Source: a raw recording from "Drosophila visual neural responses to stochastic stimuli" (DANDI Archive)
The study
The authors change the properties of single cell types in the fly motion-detection circuit and ask how the timing of excitatory and inhibitory inputs sets the speed tuning of the direction-selective cells T4 (light edges) and T5 (dark edges).

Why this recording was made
It is one of many, not chosen for what it shows, and may be uneventful. A living female fly expresses GCaMP6f in T4 and T5 (brighter when calcium rises); tetanus toxin blocks synaptic output of the amacrine cell CT1, an inhibitory input to T4. Two-photon imaging of the optic lobe, 930 nm. Left: fluorescence, fixed contrast. Right: dF/F against each pixel's 25th percentile, -30.7% (black) to +209.4% (white), dim pixels damped. The session used visual stimuli, but what was shown here, and when, is not stored. The clip is raw frames 1-780 of 12762, four averaged per frame (about 0.31 s each), 0 to 59.69 s at the stated 13 Hz (a series header says 3 Hz, taken to be an error). Smoothed by 1 px; apparently already motion-corrected, so black margins and jumps can occur. Horizontal stripes or uniform flicker are probably stray stimulus light. Scale not recorded; orientation uncertain.

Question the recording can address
With CT1 output blocked, does T4/T5 calcium signal change during this minute, and if so where and when?

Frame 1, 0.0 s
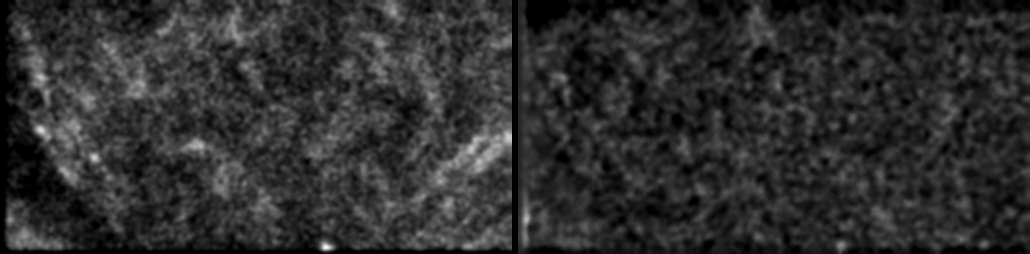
T4 and T5 are the fly's first strongly direction-selective neurons. T4 dendrites in the innermost medulla read light edges, T5 dendrites in the outer lobula read dark edges, and the axons of both sort by preferred direction into four layers of the lobula plate. From other work, each T4 dendrite combines fast excitation, from cells such as Mi1 and Tm3, with spatially offset inhibition from Mi4, C3 and CT1. Motion in the preferred direction lets excitation act before that inhibition arrives; the opposite direction brings inhibition in time to cancel it. CT1 is one huge GABAergic cell whose many terminals act almost independently, column by column, contacting T4 and T5. Tetanus toxin cleaves synaptobrevin and so stops its vesicle release, which tests whether this inhibition helps set the timing, and with it the speed tuning.

At this moment the T4/T5 population sits close to its resting calcium. GCaMP6f baseline fluorescence is dim and patchy, strongest in a curved band along one side and an oblique band on the other, probably neuropil packed with labelled processes, though I cannot assign layers. The dF/F is fine-grained, without a coherent responding band or column, so losing CT1 output has not left these cells obviously and synchronously active here.

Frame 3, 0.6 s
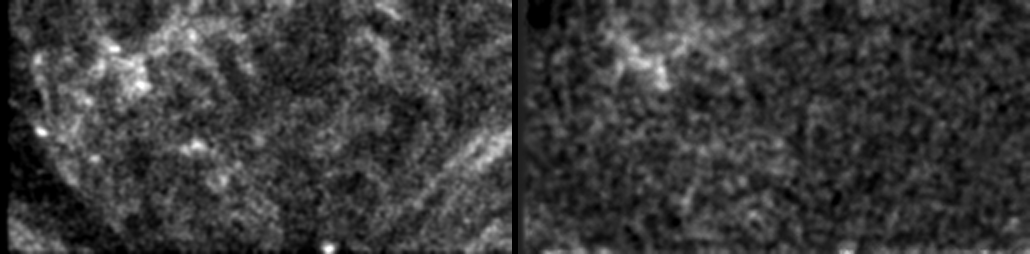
A local group of T4/T5 processes has probably just raised its calcium while most of the population stays near rest. At 0.3 s the dF/F is still nearly flat; by 0.6 s a branched, patchy strip near the curved band has brightened in both the fluorescence and the dF/F, well above the surrounding grain. The oblique band on the other side shows no matching rise.

A rise within one frame fits depolarization opening voltage-gated calcium channels, with GCaMP6f following in a fraction of a second. The depolarization is probably cholinergic, as T4 and T5 both receive fast cholinergic input. Because these neuropils are retinotopic, a restricted patch could mean an edge crossing part of the visual field, or one lobula plate layer being driven, but the stimulus is unknown. Landmarks such as the bright spot at the lower edge hold position, arguing against sideways drift, though a small focal shift remains possible. Without a CT1-intact control, the response cannot be attributed to lost inhibition.

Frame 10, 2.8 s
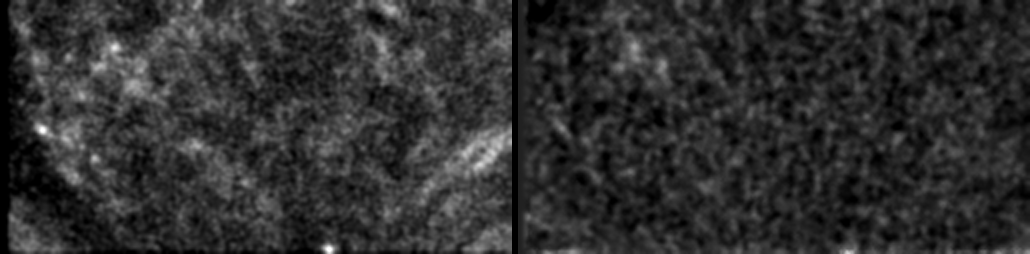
The calcium rise in the local T4/T5 group lasts about a second and a half, then fades, leaving only weak remnants by 2.8 s. From 0.6 to 1.8 s the patch stays above the surrounding dF/F grain while its brightest sites change. A fainter patch deeper in the tissue, weakly raised since 0.6 s, is clearest at 1.8 s, and a single spot on the edge of the curved band brightens too, peaking at 1.5 s. The oblique band stays near baseline throughout.

A plateau this long suggests repeated or sustained depolarization, since GCaMP6f usually decays within a few hundred milliseconds. The fading would then reflect weakening input, with calcium being pumped out and buffered. The shifting sites could be neighbouring columns recruited in turn, but no clear direction of travel emerges.

The decline is uneven: the patch drops at 2.2 s, recovers most of its height at 2.5 s and drops again. A second brief drive to the same cells would do this, though a momentary focal change could contribute, so I would not call this rhythmic firing.

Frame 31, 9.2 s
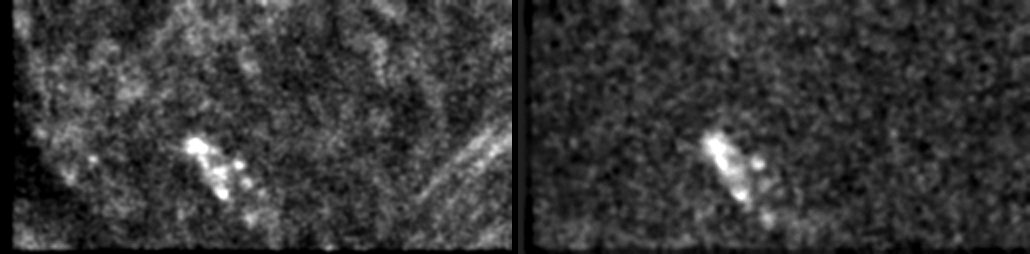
A compact group of T4/T5 processes has strongly raised its calcium, at a different site from the first response. After 2.8 s only faint, shifting dF/F remains near the curved band, and by 8.0 s the population is flat. At 8.6 s a weak, diffuse rise with one short streak comes and goes inside the band. By 9.2 s a short, beaded strip deeper in the tissue is among the brightest structures in the field and reaches the top of the dF/F scale, with separate puncta alongside it. Surrounding neuropil and the oblique band stay near baseline, so a focal shift is an unlikely explanation.

The beads are probably swellings of axon terminals or dendritic branches from a few neighbouring cells, driven together as their small part of visual space was stimulated. Such confinement shows that, with CT1 output blocked, activity can still stay local, perhaps through the remaining inhibition and high threshold. The lower-edge spot used earlier as a landmark has nearly disappeared and the margins shift, so I trust the faint 7.1 s patches less.

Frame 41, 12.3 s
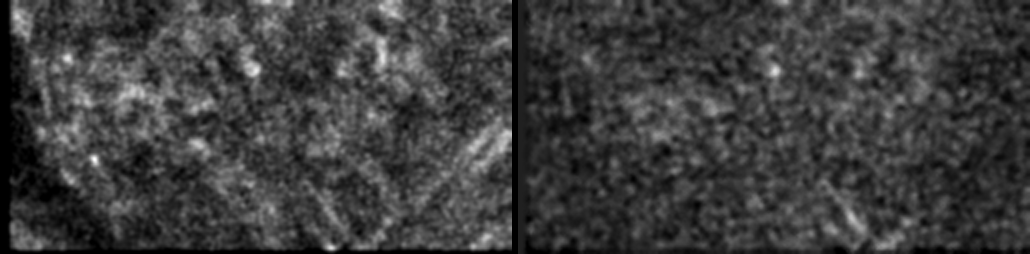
The compact T4/T5 group returns toward resting calcium, and then cells across the neuropil are driven. The strip is still bright at 9.5 s, has lost most of its rise by 9.8 s, lingers weakly until about 10.8 s and is flat by 11.7 s. This looks like a brief depolarization followed by pumping and buffering of calcium, so blocking CT1 output does not prevent recovery here. A small neighbouring site brightens at 11.4 s and is gone by 11.7 s.

At 12.0 s two compact groups on the far side of the neuropil nearly double their fluorescence, probably terminals or branches of a few cells each, excited at other retinotopic positions or in another layer. They are already fading at 12.3 s, when an isolated spot brightens and thin, straight processes appear near the lower edge. Straight neurites appearing at once could be fibres of newly active cells, or could have moved slightly into focus.

A faint brightening since about 8.6 s adds equally to dim and bright tissue, so it is more likely stray stimulus light than calcium.

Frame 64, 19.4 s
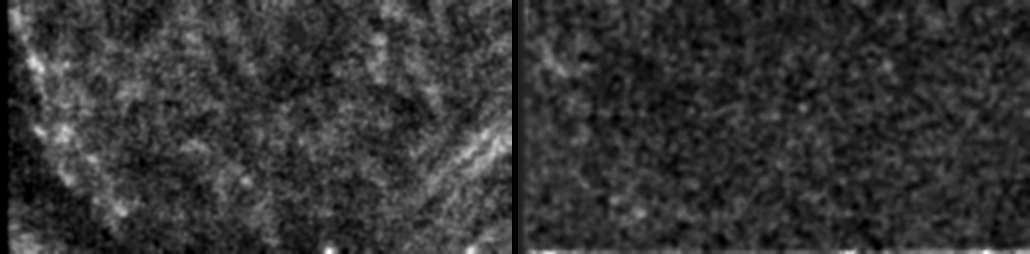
Small, separate groups of T4/T5 processes raise their calcium in turn, then recover. The isolated spot and the straight lower neurites stay bright until 12.9 s and are gone by 13.5 s, and a diffuse patch inside the curved band comes and goes at 14.2 s. A clustered patch beside the band brightens at 14.8 s and has mostly faded by 15.4 s. A compact pair of spots then lights up far across the neuropil at 16.0 s, where one of the 12.0 s groups had been active. By 16.9 s it has faded, leaving a faint, diffuse rise back toward the band, and by 18.2 s the population is flat.

The order of sites jumps back and forth, which fits brief local excitation of different retinotopic positions better than one wave spreading through the neuropil. Reuse of the far-side site suggests the same few cells were excited twice, about 4 s apart. With CT1 output blocked, other inhibition and membrane threshold may still keep these events apart, though no control shows this.

At 19.4 s a weak rise follows the curved band while the lower margin also brightens, so calcium entry and a small movement of the tissue are both possible.

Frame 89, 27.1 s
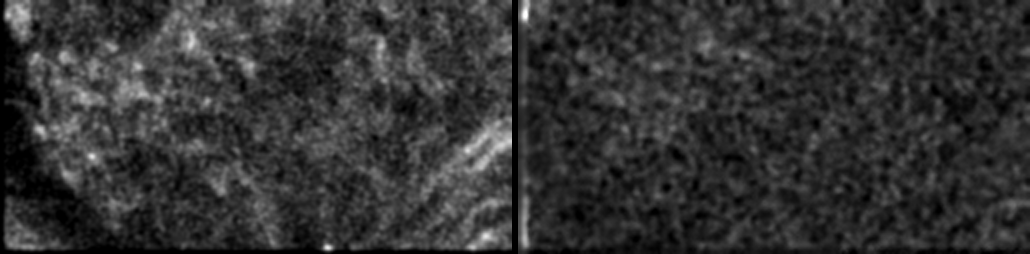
T4/T5 processes along the curved band raise their calcium in three pulses, followed by weaker activity deeper in the neuropil. After weak signals along the band at 19.7 and 20.0 s, a thin row brightens from 20.6 s and peaks at 20.9 to 21.2 s. The band is near baseline by 21.8 s, and much the same row returns at 23.1 s, is nearly gone by 23.7 s, and peaks again as beads at 24.6 s with a diffuse halo on its inner side. By 25.8 s the band has recovered while a faint strip has risen deeper in, and at 27.1 s a diffuse patch lies between the two sites, so this is not a simple outward wave.

The row probably contains terminals or branches from neighbouring columns sharing one layer, re-excited at intervals of roughly 2 s. Separate layers could then respond in turn as the stimulus changes direction, but that is a guess. With CT1 output blocked, these cells still recover within about a second.

The lower margin stays steady through the 20.9 and 23.1 s pulses, so calcium entry explains them better than movement. The bright side margin at 27.1 s indicates a shift, making that last patch less certain.

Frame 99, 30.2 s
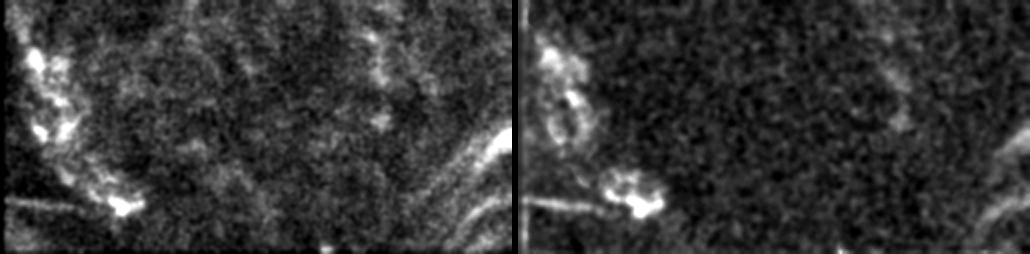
T4/T5 processes along the curved band have just produced one of the strongest responses so far. The faint patch inside the band fades by 28.0 s and the region is still flat at 29.5 s, but by 30.2 s two beaded clusters near the top of the dF/F scale line the band, separated by a weaker stretch. One forms a loop around a dark core, perhaps processes wrapping an unlabelled profile.

A thin, straight neurite running outside the band also brightens and ends at the lower cluster. It is probably a fibre of an active cell carrying the depolarization, which opens calcium channels along its length as well as in its terminals or dendrites. A faint row of spots rises far across the neuropil, so two separate sites may share a stimulus, while the tissue between stays near rest.

The oblique band brightens more slowly, from 28.6 s onward, as smooth strands at the field's edge; this could be a slow calcium rise or tissue drift.

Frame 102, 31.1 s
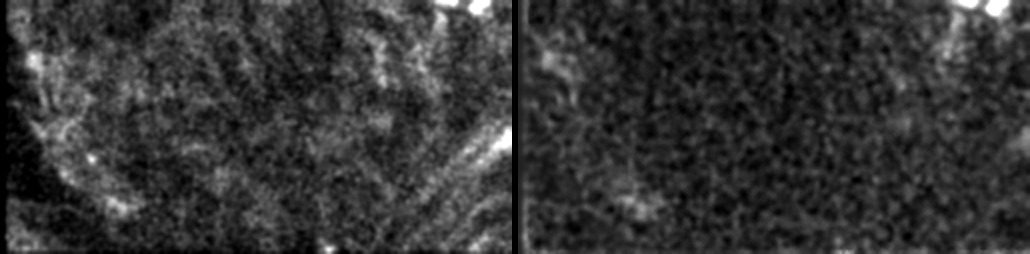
The T4/T5 processes along the curved band reach peak calcium and then recover within about two frames, while activity appears on the far side of the neuropil. Both beaded clusters strengthen at 30.5 s, the upper one saturating the dF/F scale. By 30.8 s the upper cluster has thinned to a streak, and by 31.1 s only weak remnants persist. Excitation has probably ended, leaving pumps and buffers to clear calcium.

The straight neurite falls to less than half its peak at 30.8 s, when the clusters still hold about two thirds or more of theirs, and reaches baseline at 31.1 s. A thin process can clear calcium faster because of its high surface-to-volume ratio, but a focal shift could also dim it, so my reading of it as an active fibre is less secure.

Across the neuropil, the faint row dims as a neighbouring strip brightens at 30.5 s. One intense spot, then two, follow at the adjoining margin. Neighbouring columns or layers may be responding in turn, although tissue moving into view could explain the marginal spots.

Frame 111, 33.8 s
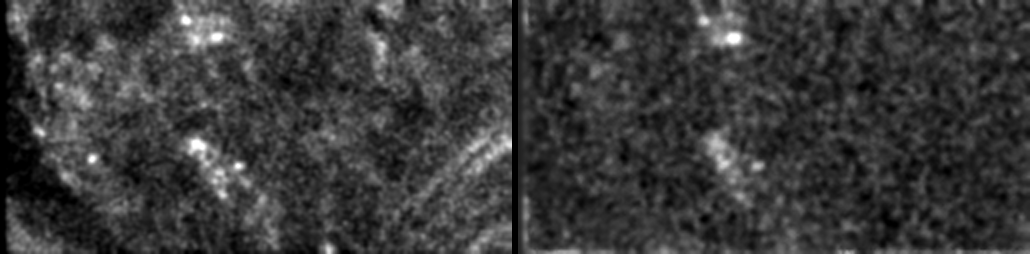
T4/T5 processes along the curved band are re-excited briefly and weakly, and then two groups deeper in the neuropil respond. The band is at rest by 31.4 s, but at 32.3 s both of its clusters brighten again with a bright spot between them, at well under half their earlier peak and without the straight neurite. The rise is mostly gone by 32.6 s. The intense marginal spots fade after 31.7 s, and the population is nearly flat from 32.9 to 33.5 s. By 33.8 s a cluster with two very bright puncta and an oblique beaded strip are both active, with quiet tissue between them.

The strip lies exactly where the 9.2 s response was and has the same beads, so the same few cells have probably been excited again about 24.6 s later. The two groups share their onset within one frame, which fits one stimulus exciting two retinotopic positions, though coincidence is possible.

With CT1 output blocked, excitation at two sites still leaves the intervening neuropil near baseline, so some spatial confinement persists.

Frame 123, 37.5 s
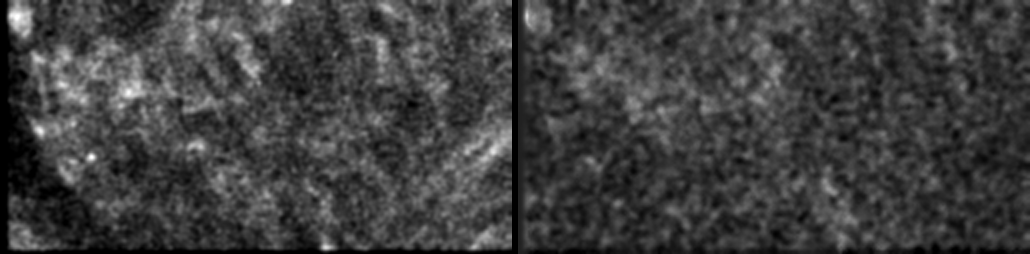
The two active T4/T5 groups stay high for at least 0.6 s and then recover together, so the drive to both probably ended at about the same time. At 34.5 s the oblique strip is still bright and the other cluster has extended into an arched strand. Short processes at three further sites have joined them, and by 35.1 s all are near baseline. This shared onset and offset strengthens the case for a common stimulus, though some of the added strands may have moved into focus as the lower margin brightened.

From 34.8 to 35.1 s small puncta and then a weaker, diffuse rise replace them just inside the curved band, possibly other columns or another layer being driven next. The population is flat at 35.7 and 36.3 s, then a broad, low rise returns there by 37.5 s, perhaps weak calcium entry spread over many fine processes. Thin, straight processes brighten weakly near the lower edge in the same frame, where similar ones appeared at 12.3 s, about 25 s before.

The rounded profile at the tissue corner persists through the quiet frames, so it has more likely moved into view than become active.

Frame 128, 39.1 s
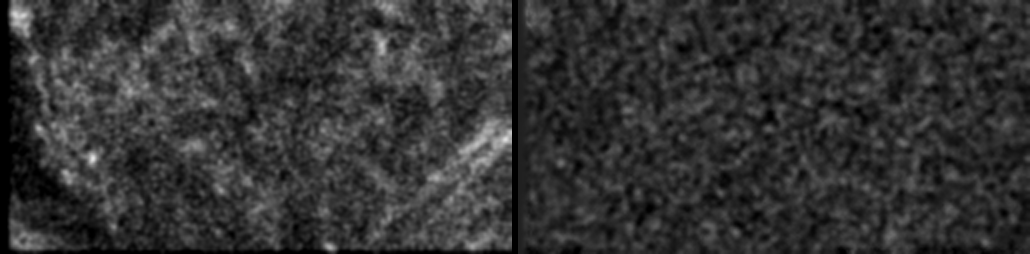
The T4/T5 population falls back to resting calcium and stays there for about a second. The broad, low rise inside the curved band is mostly gone by 37.8 s, and from 38.2 to 39.1 s no cluster or strip of processes stands above the dF/F grain. Loss within about one frame fits a small, brief calcium load cleared by pumps and buffers. Because the rise was so weak and diffuse, a momentary focal change remains possible.

The cells may be quiet because the stimulus paused, moved in a direction these layers do not prefer, or left their part of visual space. Blocking CT1 output therefore does not leave this population continuously active, probably because threshold and the remaining inhibition still hold it at rest.

The oblique band stays bright in fluorescence while its dF/F is flat, so its brightness here reflects baseline GCaMP6f in labelled processes rather than a response.

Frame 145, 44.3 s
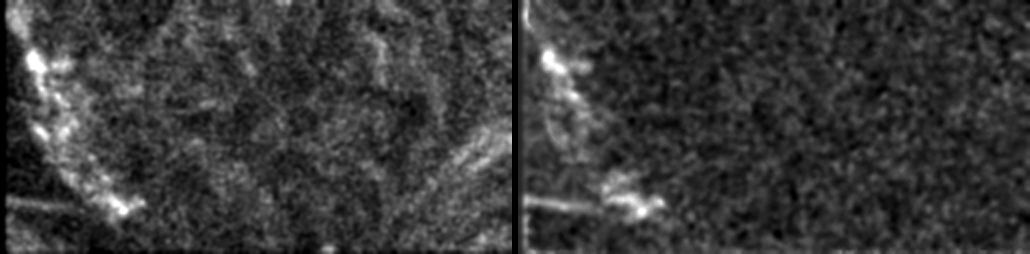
The same T4/T5 processes that responded at 30.2 s have probably been driven again, after several seconds near rest. From 39.1 to 43.4 s only a faint, diffuse patch inside the curved band at 41.5 s stands out. At 43.7 s a thin row begins to brighten along the middle of the band and is clear by 44.0 s. By 44.3 s two beaded clusters line the band, the upper near the top of the scale, with a weaker loop between them, and the straight neurite again runs to the lower cluster.

The row resembles the one that pulsed from 20.9 to 24.6 s, so two sets of processes, the row and the clusters with their neurite, seem to be excited in succession. That repetition suggests fixed sets of cells receiving recurrent excitation, perhaps from a repeated stimulus, though spontaneous input is possible. The neurite's return with the clusters strengthens my earlier reading of it as an active fibre.

Unlike 30.2 s, no far-side row accompanies the band, so those two sites are not obligatorily coupled. With CT1 output blocked, deeper neuropil still stays near baseline during a strong response.

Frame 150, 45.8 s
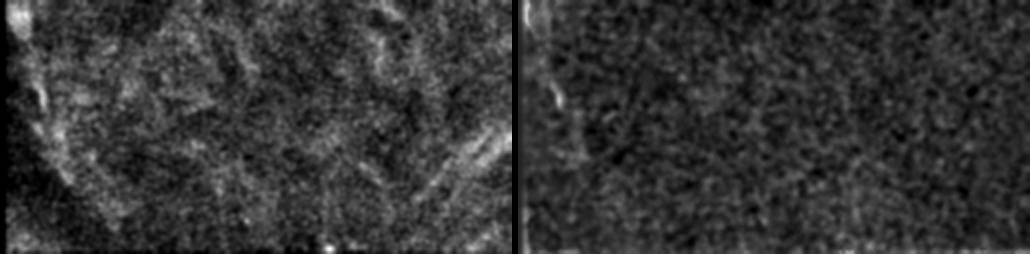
The active T4/T5 group shifts along the curved band before it recovers, as activity passes from the clusters back to the thin row. Both clusters stay high at 44.6 s while the straight neurite dims, and by 44.9 s the lower cluster is fading as beads brighten in the stretch between them. At 45.2 s a thin, nearly continuous row fills that stretch and reaches the top of the dF/F scale. It weakens at 45.5 s, leaving one short streak by 45.8 s.

The lower part of this stretch was already active at 44.0 s, dimmed while the clusters peaked, and now returns more strongly, so the row and the clusters are probably different processes with separate inputs, perhaps in different layers or of different direction preference. The row fills between the clusters instead of advancing from one end, so it does not look like a simple travelling wave. A small focal movement could mimic part of this alternation.

With CT1 output blocked, recovery again takes under a second from the second peak, and deeper neuropil stays near rest.

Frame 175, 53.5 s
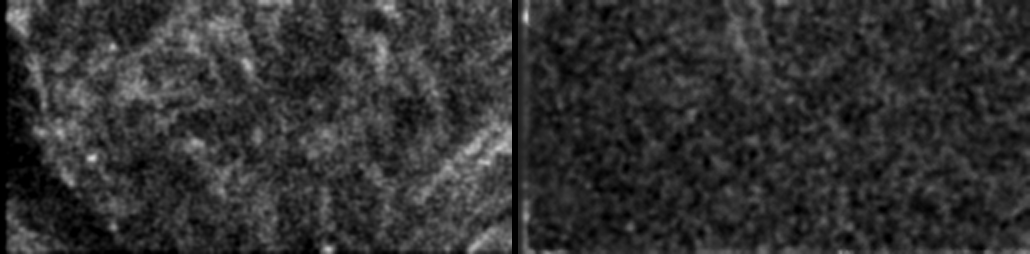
T4/T5 processes along the curved band are driven again after the 45.8 s decline, and small groups elsewhere then respond in turn. At 47.1 s a weak, diffuse rise is brightest at the band's lower end. At 48.3 s the thin row of beads reappears, peaks at 48.6 s and is almost flat by 49.2 s, without the clusters or the straight neurite. The row can therefore be excited on its own.

A broad, low rise then crosses the deeper neuropil at 50.5 s, followed by two far-side spots at 50.8 s, an oblique strip just inside the band at 51.4 s and one intense spot on the band's edge at 52.6 s. Each lasts about one to two frames, as expected from brief depolarizations cleared by pumps and buffers, and the intervals between them are close to rest. The single spot is probably one terminal or branch, which shows how local activity can stay with CT1 output blocked.

At 53.5 s two faint strands appear deeper in. They could be weak calcium entry at a new site, but the fluorescence pattern near the band also changes, so movement is possible.

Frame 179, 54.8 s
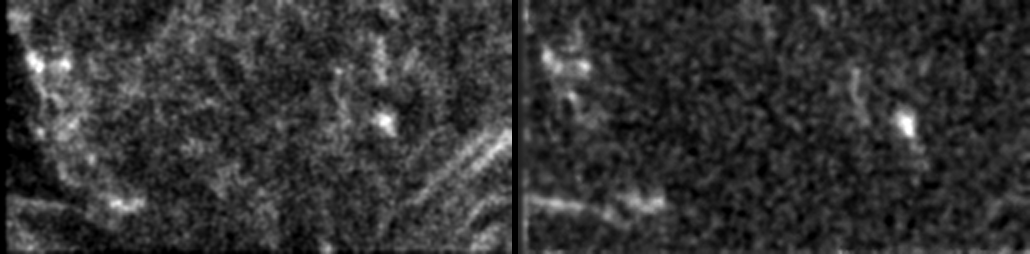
The T4/T5 processes that responded at 30.2 and 44.3 s have probably been driven again, now with a visible order of recruitment. The deeper strands of 53.5 s are gone one frame later, and only a faint, diffuse patch rises inside the curved band at 54.2 s. By 54.5 s the straight neurite and the lower cluster are clearly active, while the upper band shows only weak spots. Those grow into bright beads by 54.8 s, joined by an intense spot and a thin strand across the neuropil.

The neurite rising with the lower cluster fits one active cell or bundle, with columns near the upper cluster excited about 0.3 s later, as a moving edge could do. This response comes about 24.5 s after the one at 30.2 s, nearly the interval that separated the two responses of the deeper strip at 9.2 and 33.8 s. A stimulus cycle of about 24 to 25 s, with the 44.3 s response a second encounter inside it, is therefore plausible.

A focal shift would not easily explain such staggered onsets, although the oblique band changes slightly. With CT1 output blocked, the tissue between the active sites stays near rest.

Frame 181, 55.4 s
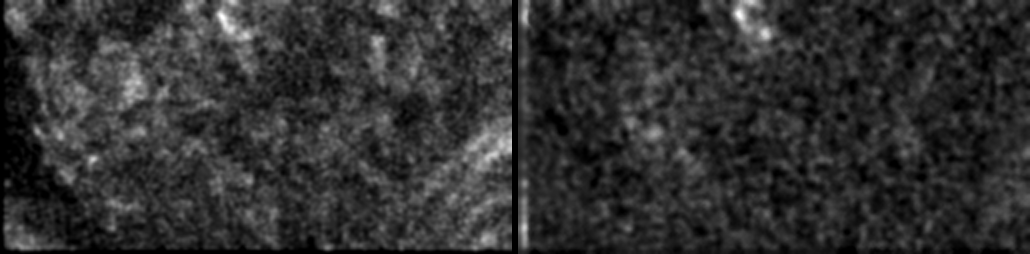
The T4/T5 processes along the curved band lose most of their calcium signal within one frame, as another group becomes active between them and the far-side site. By 55.1 s the straight neurite and both clusters are close to baseline together, and the intense far-side spot has dropped to a dim patch that is gone by 55.4 s. The strands of the oblique band are still resolved at 55.1 s, so ended excitation and calcium clearance explain this drop better than loss of focus.

The new group starts as a diffuse clump at 55.1 s and sharpens into two bright spots by 55.4 s, probably terminals or branches of a few cells driven next, in other columns or another layer. The oblique band blurs at 55.4 s, however, so movement may contribute to the sharpening and to the weak patch inside the curved band.

Unlike the responses at 30.2 and 44.3 s, no streak outlasts the neurite, so that recovery sequence is not fixed. With CT1 output blocked, activity still stays local and brief.

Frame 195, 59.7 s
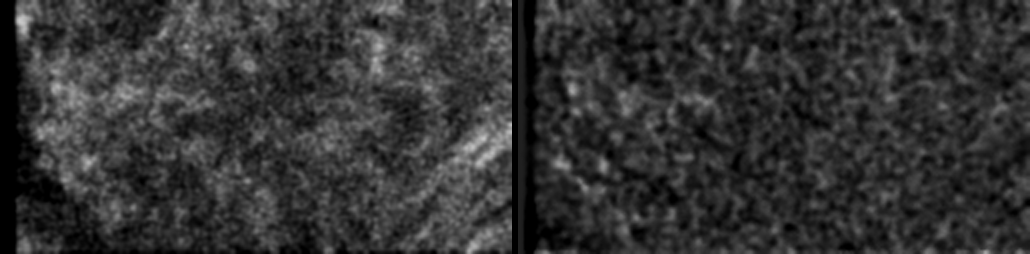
A large T4/T5 group inside the curved band fires once, the population rests, and then other small groups fire in turn. At 55.7 s a branched, patchy cluster brightens strongly inside the band while the paired spots beyond it persist. By 56.0 s both are fading, and by 57.5 s the dF/F is flat. At 57.8 s a short, intense streak appears close to the paired spots but nearer the band, probably a few terminals or one branch of a neighbouring cell. It strengthens until 58.5 s and is gone by 59.1 s, so its drive lasted most of a second. A separate punctum and a small branched strand then rise within a broad, faint signal.

The strand persists weakly at 59.7 s, fitting modest calcium entry into fine processes. The spots now scattered along the band are less trustworthy, because the tissue margin shifts in the same frame.

Over this minute, with CT1 output blocked, T4/T5 calcium does change, as brief, local events, many beside the curved band and separated by rest. Whether blocking CT1 altered their size or timing needs the stimulus record and matched intact flies.

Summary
T4 and T5 compare fast excitation with offset inhibition across neighbouring columns, so each cell favours one direction of edge motion; GCaMP6f reports the resulting calcium entry. Here tetanus toxin removes CT1's GABA release. From other work, T4 dendrites keep GABA input from Mi4 and C3, whereas CT1 is the only inhibitory columnar input to T5 dendrites (PMC6338461). Across the minute, small groups of T4/T5 processes raised calcium briefly and then returned to rest. A patch inside the curved band was active from 0.6 to 2.5 s, a compact deeper strip at 9.2 s, and far-side groups at 12.0 and 16.0 s. A thin row along the band pulsed at 20.9, 23.1 and 24.6 s and again at 44.0, 45.2 and 48.6 s. The band's two clusters and the straight neurite responded at 30.2–30.8, 44.3–44.6 and 54.5–54.8 s, with a weak response of the clusters alone at 32.3 s. The deeper strip and a second group rose and fell together at 33.8–34.8 s. Smaller sites followed at 50.5–52.6 s, a larger patch at 55.7 s and a streak at 57.8–58.8 s. Most events faded within about a second, as expected when excitation ends and pumps and buffers clear calcium.

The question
The movie answers this partly. T4/T5 calcium clearly changes, in brief, local events, many along the curved band and others deeper or across the neuropil. The best evidence is at 9.2, 30.2–30.8, 33.8–34.5, 44.3–45.2, 54.5–54.8 and 55.7 s, where groups of processes brighten strongly while nearby tissue stays near baseline; 39.1 s shows rest. A slow, even brightening around 9–17 and 34–46 s adds equally to dim and bright tissue and has a similar time course in a genetic-control fly, so it is probably stray stimulus light. Events at 12.3, 19.4 and 59.7 s are less certain because the tissue or focus may have shifted. The layers, the T4 or T5 identity of each process, and the stimulus are unknown. The one control fly examined also shows brief, local events, but its field of view and brightness differ, so the movie cannot show whether blocking CT1 changed the size, timing or speed tuning of these responses.

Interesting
1. Activity patterns recur after about 24 to 25 s: the deeper strip at 9.2 and 33.8 s, the neurite with the band clusters at 30.2 and 54.5–54.8 s. The stray-light rhythm has a similar period in the control fly, so a repeating stimulus probably drives the same cells. I am fairly sure of the recurrence, moderately sure of its cause, since few cycles fit in the minute. The rest of the recording and the stimulus log would test this.

2. The thin row along the band and the clusters with the neurite behave as separate sets: at 44.0–45.2 s the order was row, clusters, row, and at 48.6 s the row fired alone. They may be different layers or direction subtypes. My confidence is moderate, because small focal movements could mimic part of it. Faster volumetric imaging with a calcium-insensitive red marker and edges of known direction would separate these.

3. Two separated deeper groups rose and fell together at 33.8–35.1 s, with quiet neuropil between. They may share a stimulus, or be branches of the same cells. The strip was strongly active at 9.2 s without so clear a partner, so the coupling is not fixed. I am fairly sure of the co-activity, unsure of the link. Receptive-field mapping and sparse single-cell labelling would tell.

